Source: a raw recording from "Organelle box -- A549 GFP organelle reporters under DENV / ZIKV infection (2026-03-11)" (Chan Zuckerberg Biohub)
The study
Live A549 human lung adenocarcinoma cells, each well carrying one GFP-tagged organelle marker, were imaged on a spinning-disk confocal in two uninfected wells, a Dengue-virus well and a Zika-virus well.

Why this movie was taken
It is one uninfected control field, from well B1, in a systematic collection for comparing organelle reporters with and without virus; for this marker there are 18 uninfected, 9 Dengue and 9 Zika fields. It was not chosen for any event and may be uneventful. Left panel: GFP-tagged MAP1LC3B, a marker for autophagosomes, as a maximum projection that may not span the full cell depth (gamma 0.7, fixed contrast, brightest parts can saturate). Right panel: the same field in label-free phase, one plane. Scale 0.353 µm per pixel. There are only 4 frames, at 0, 6, 12 and 18 h after the first, so cells can move, divide or detach unseen between frames. Filming began a few hours after virus was added to the infected wells; this well received none. Bleaching, drift and focus are uncorrected. Fields of one well may overlap and are not independent replicates.

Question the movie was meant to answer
Without virus, how do the MAP1LC3B signal (level and distribution) and the cells' shape, number and arrangement compare across 18 h, as a baseline for the infected wells?

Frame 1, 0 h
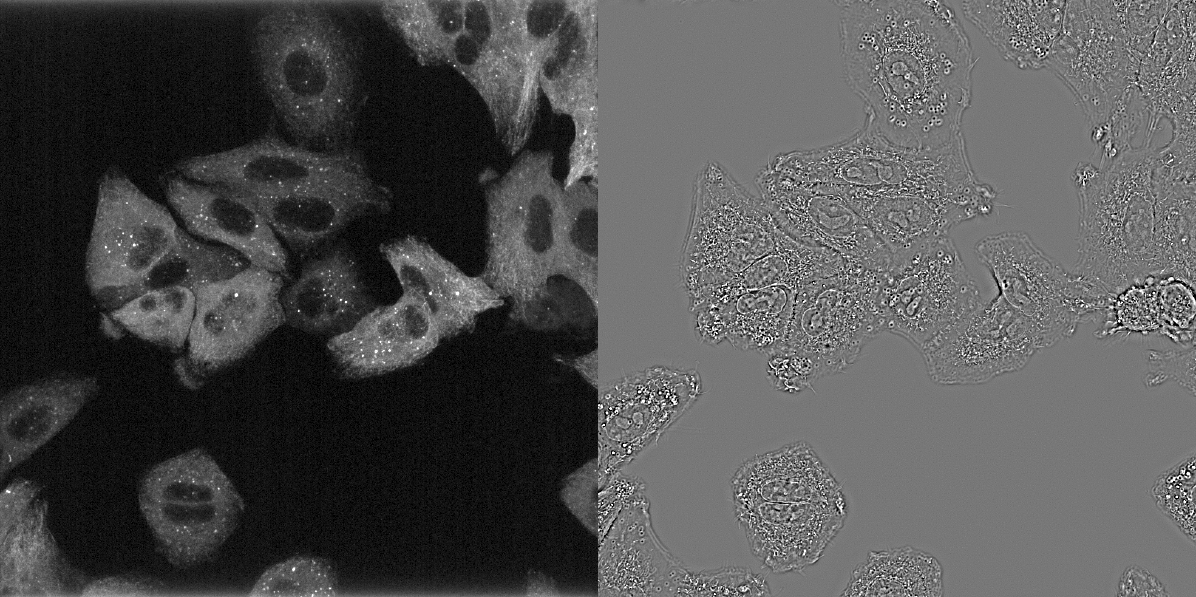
These A549 cells appear to be running low-level, basal autophagy. MAP1LC3B (LC3) is normally made as a soluble cytosolic protein. When a cell builds an autophagosome, some LC3 is coupled to phosphatidylethanolamine on the growing membrane, which later fuses with lysosomes, where cargo and the LC3 inside are degraded. Diffuse signal therefore mostly reports the soluble pool, and puncta report probable autophagic membranes. Puncta count alone cannot separate faster formation from slower clearance. Dengue and Zika viruses are known to interact with this pathway, so this uninfected field tests how far it drifts by itself.

At the start, most LC3 is spread through the cytoplasm and is weaker in the nuclei, with a few to a few dozen puncta per cell. Several cells also show a fine fibrous pattern, probably LC3 associated with microtubules, as its name implies. Reporter level differs between neighbours, which probably reflects expression as well as cell thickness. Most nuclei are single ovals, but one in the left island is deeply indented and the upper right-hand group holds a cluster of three LC3-poor bodies, so irregular nuclei are already part of this population.

The cells are spread and adherent, in islands with open substrate between them, and phase shows many granules and vesicles. One isolated outline holds two parallel, elongated nuclei with a fine straight line between them, so it is either a binucleate cell or two daughters still pressed together. Two rounded, refractile bodies abut beside the right-hand group, with weak, diffuse LC3 and retraction fibres below; they may be a cell finishing division, though their blebbed surface leaves a dying cell possible.

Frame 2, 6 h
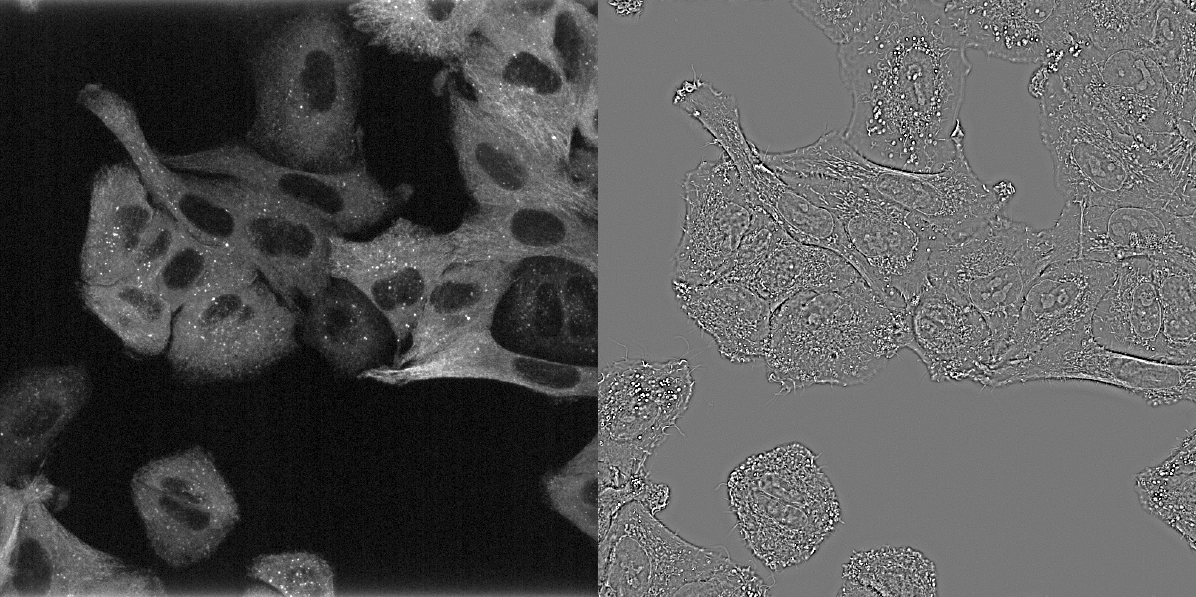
The cells mainly reorganised by migration while LC3 stayed close to its basal pattern. The bright, puncta-rich pair now joins the right-hand group as a nearly continuous sheet, probably through crawling and spreading. A cell in the left island has sent a long, narrow process onto open substrate. Where cells stretch, the LC3 fibres run along the long axis, as expected if LC3 decorates aligned microtubules.

Puncta remain modest and uneven between cells, at about 1.1 per 100 µm² of cell area as at 0 h, with no general rise or collapse of the diffuse pool. In other cells LC3 puncta can persist for about 30 min (PMC7138195), so most puncta are probably new ones, with formation and clearance roughly balanced; the frames cannot show flux. A cell on the lower edge of the left island has a small LC3-poor body beside its nucleus, possibly a micronucleus or a lobe.

The isolated outline still holds two nuclei and has hardly changed in area (about 1,100 to 1,160 µm²), so it is not simply in late division. A line still lies between the nuclei and an LC3-poor seam now runs from it to the cell margin, so it may be two closely pressed daughters rather than one binucleate cell. The refractile bodies are gone, and a weakly expressing territory with two spread nuclei lies there, which favours a mitotic cell that has re-spread over a dying one; detachment remains possible.

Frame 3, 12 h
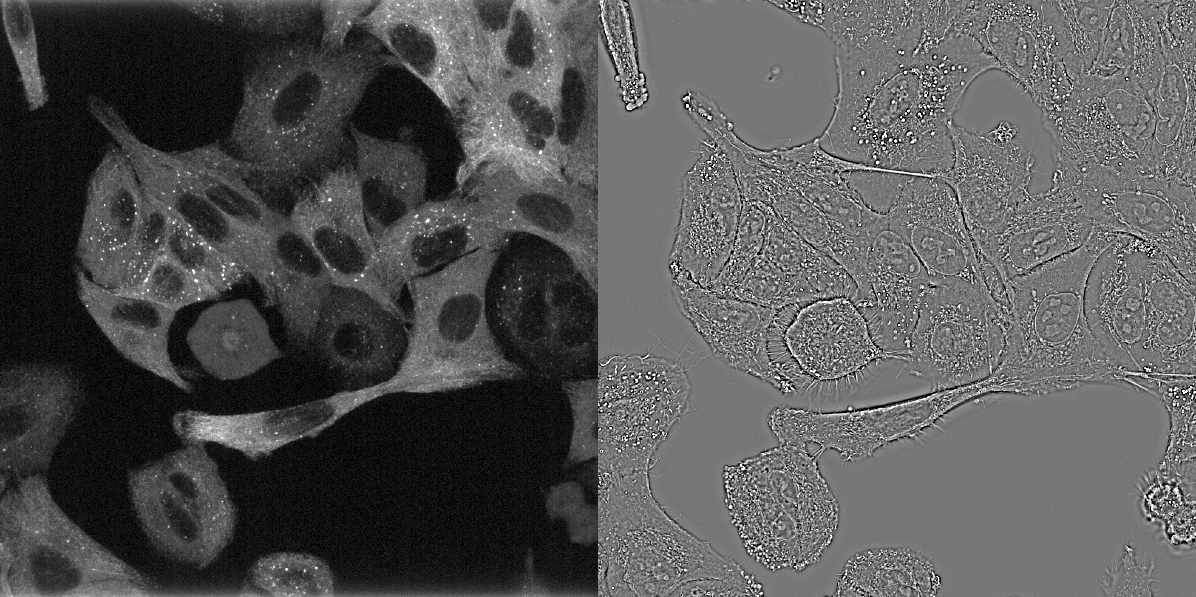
One cell on the lower edge of the left island has probably entered mitosis. It has pulled in from its spread shape, leaving fine retraction fibres toward the substrate and neighbours, and LC3 now fills it almost evenly with no LC3-poor nucleus, as expected once the nuclear envelope breaks down. The faint central ring, about 3 µm across, could be LC3 on spindle microtubules or a spindle pole seen near end-on, with chromosomes in the slightly LC3-poorer zone around it. It holds few puncta, whereas the cell in this place at 6 h held many. In other cells autophagosome formation is repressed in mitosis (PMC7138195), though one frame cannot show the cause. A second, two-lobed rounded cell at the right edge, with retraction fibres and even LC3, may also be dividing.

Larger, brighter puncta now cluster in the neighbouring island cells, where their density rises from about 1.6 to 2.7 per 100 µm², and in one cell of the central sheet, so autophagic membranes may have accumulated locally, through either more formation or slower clearance. Other cells change little.

The cell at the sheet's lower margin has probably crawled out, its nucleus advancing roughly 90 µm behind a broad front with LC3 fibres aligned along it. A spindle-shaped cell also reaches in from the upper left edge. The isolated outline keeps two nuclei, which still fits either a binucleate cell or two adhering daughters.

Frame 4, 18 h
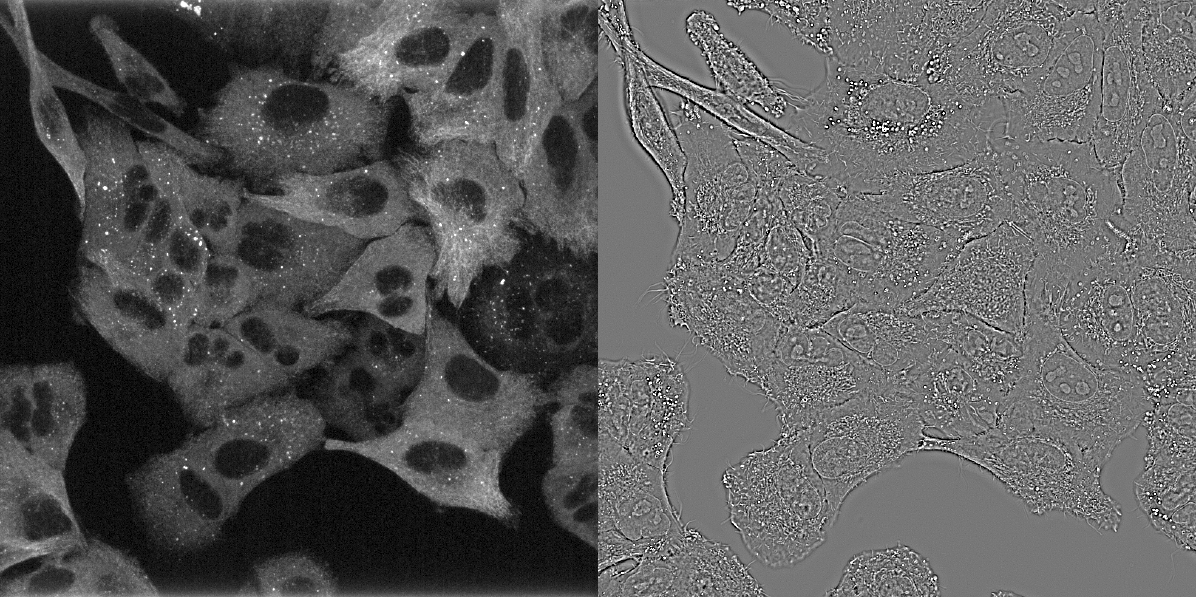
Several cells have probably passed through mitosis with faulty chromosome segregation or nuclear reassembly. The mitotic cell is gone; its place is now held by two spread neighbours, plausibly its daughters. One has a large and a small LC3-poor body, the other about three, as when separated chromosomes each regain an envelope. Phase shows fine rims around these bodies and nucleoli in the larger ones, so they are more likely nuclei than vacuoles. Lobed or multiple nuclei now also appear in other island cells that mostly showed single ovals at 12 h. The weakly expressing cell in the middle, which had one round nucleus, gives way to a territory with several separate LC3-poor bodies. Without a DNA marker, failed cytokinesis and nuclear deformation remain alternatives. Some nuclei were irregular from 0 h, so A549 chromosomal instability may contribute, as may imaging stress; such nuclei in infected wells would not by themselves indicate virus.

The crawling cell has probably reversed, its nucleus back near the sheet with a thin tail behind. Spindle-shaped cells have entered at the upper left. Migration, spreading and probably division have closed most internal gaps, and cells now cover about 78% of the field, up from 62%. The formerly isolated outline's two nuclei now seem to lie in adjoining cells with similar LC3 levels and a border between them, perhaps daughters that have spread apart, though a neighbour's arrival is possible.

LC3 stays mainly diffuse; bright puncta persist in the left island and have increased in the vesicle-rich cell at the top, but have not spread generally.

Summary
These uninfected A549 cells kept up what looks like basal autophagy while they spread, migrated and probably divided. Cells hold most LC3 in a soluble pool and couple some to growing autophagosome membranes, which lysosomes later clear. Accordingly, the MAP1LC3B reporter stayed mainly diffuse and weaker in nuclei, with uneven puncta, from 0 to 18 h.

At 0 h the cells formed islands separated by open substrate, and a rounded pair beside the right-hand group was perhaps finishing division. By 6 h a puncta-rich pair had joined that group. At 12 h one cell of the left island was probably in mitosis, holding nearly uniform LC3 and few puncta, while several neighbours carried larger, brighter puncta. A cell also extended from the sheet's lower margin, and had probably drawn back by 18 h.

At 18 h two spread cells, plausibly daughters, occupied the mitotic cell's place, and most gaps between islands had closed. Several cells then showed lobed or multiple nuclei, possibly from faulty division; a few nuclei already looked irregular at 0 h.

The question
The movie answers the question partly. LC3 level and distribution drifted little: the median signal within cells rose by about 13% over 18 h, so there is no sign of strong bleaching, and detected puncta stayed near 1.0 to 1.2 per 100 µm² of cell area. Two other uninfected fields, one from this well and one from well A1, gave similar values (0.9 to 1.3). Puncta increased only locally, roughly doubling in density in part of the left island by 12 h and in one vesicle-rich cell at the top by 18 h. Cell arrangement changed much more: cells covered about 46% of the field at 0 h and 78% at 18 h, going from islands to a nearly continuous sheet, with shapes ranging from spread to spindle-like. Nuclei appear more numerous at 18 h, but division cannot be separated from entry at the field's edges, which did occur at the upper left. Uncorrected bleaching and focus and limited depth weaken intensity comparisons, and puncta do not report flux. One field cannot define the well's baseline, and no infected cells are shown for comparison.

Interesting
1. Lobed or multiple LC3-poor bodies become common by 18 h, including in both probable daughters. The cell in the mitotic cell's place at 6 h already had a small body beside its nucleus, and two other uninfected fields also hold many lobed nuclei. This could mean chromosome missegregation, through A549 instability or imaging stress; strong illumination is known to cause mitotic defects in human cells (PMC10620154). I am moderately sure the nuclei are abnormal and unsure of the cause. A DNA dye, a lamin marker, imaging every few minutes and unilluminated control wells would test it.

2. Some cells carry LC3 fibres that follow their long axis, clearest at 6 and 12 h. LC3 probably binds microtubules, perhaps more visibly when overexpressed. I am moderately sure. Tubulin co-labelling, nocodazole and a lipidation-deficient LC3 mutant would separate this from autophagic membrane.

3. A large cell at the top keeps many refractile vesicles around its nucleus in every frame. Its LC3 puncta lie near them about as often as chance predicts, at most slightly more at 18 h, when its puncta are most numerous. The vesicles could be lipid droplets or lamellar bodies; lamellar bodies mature through autophagy in alveolar type II cells (PMC8771840), so lack of LC3 would not exclude an autophagic origin. I am sure they persist as a population but not what they are. Neutral-lipid and lysosome dyes, with and without bafilomycin, would test this; it matters because dengue is known to trigger lipid-droplet autophagy in other cells (PMC3185800).

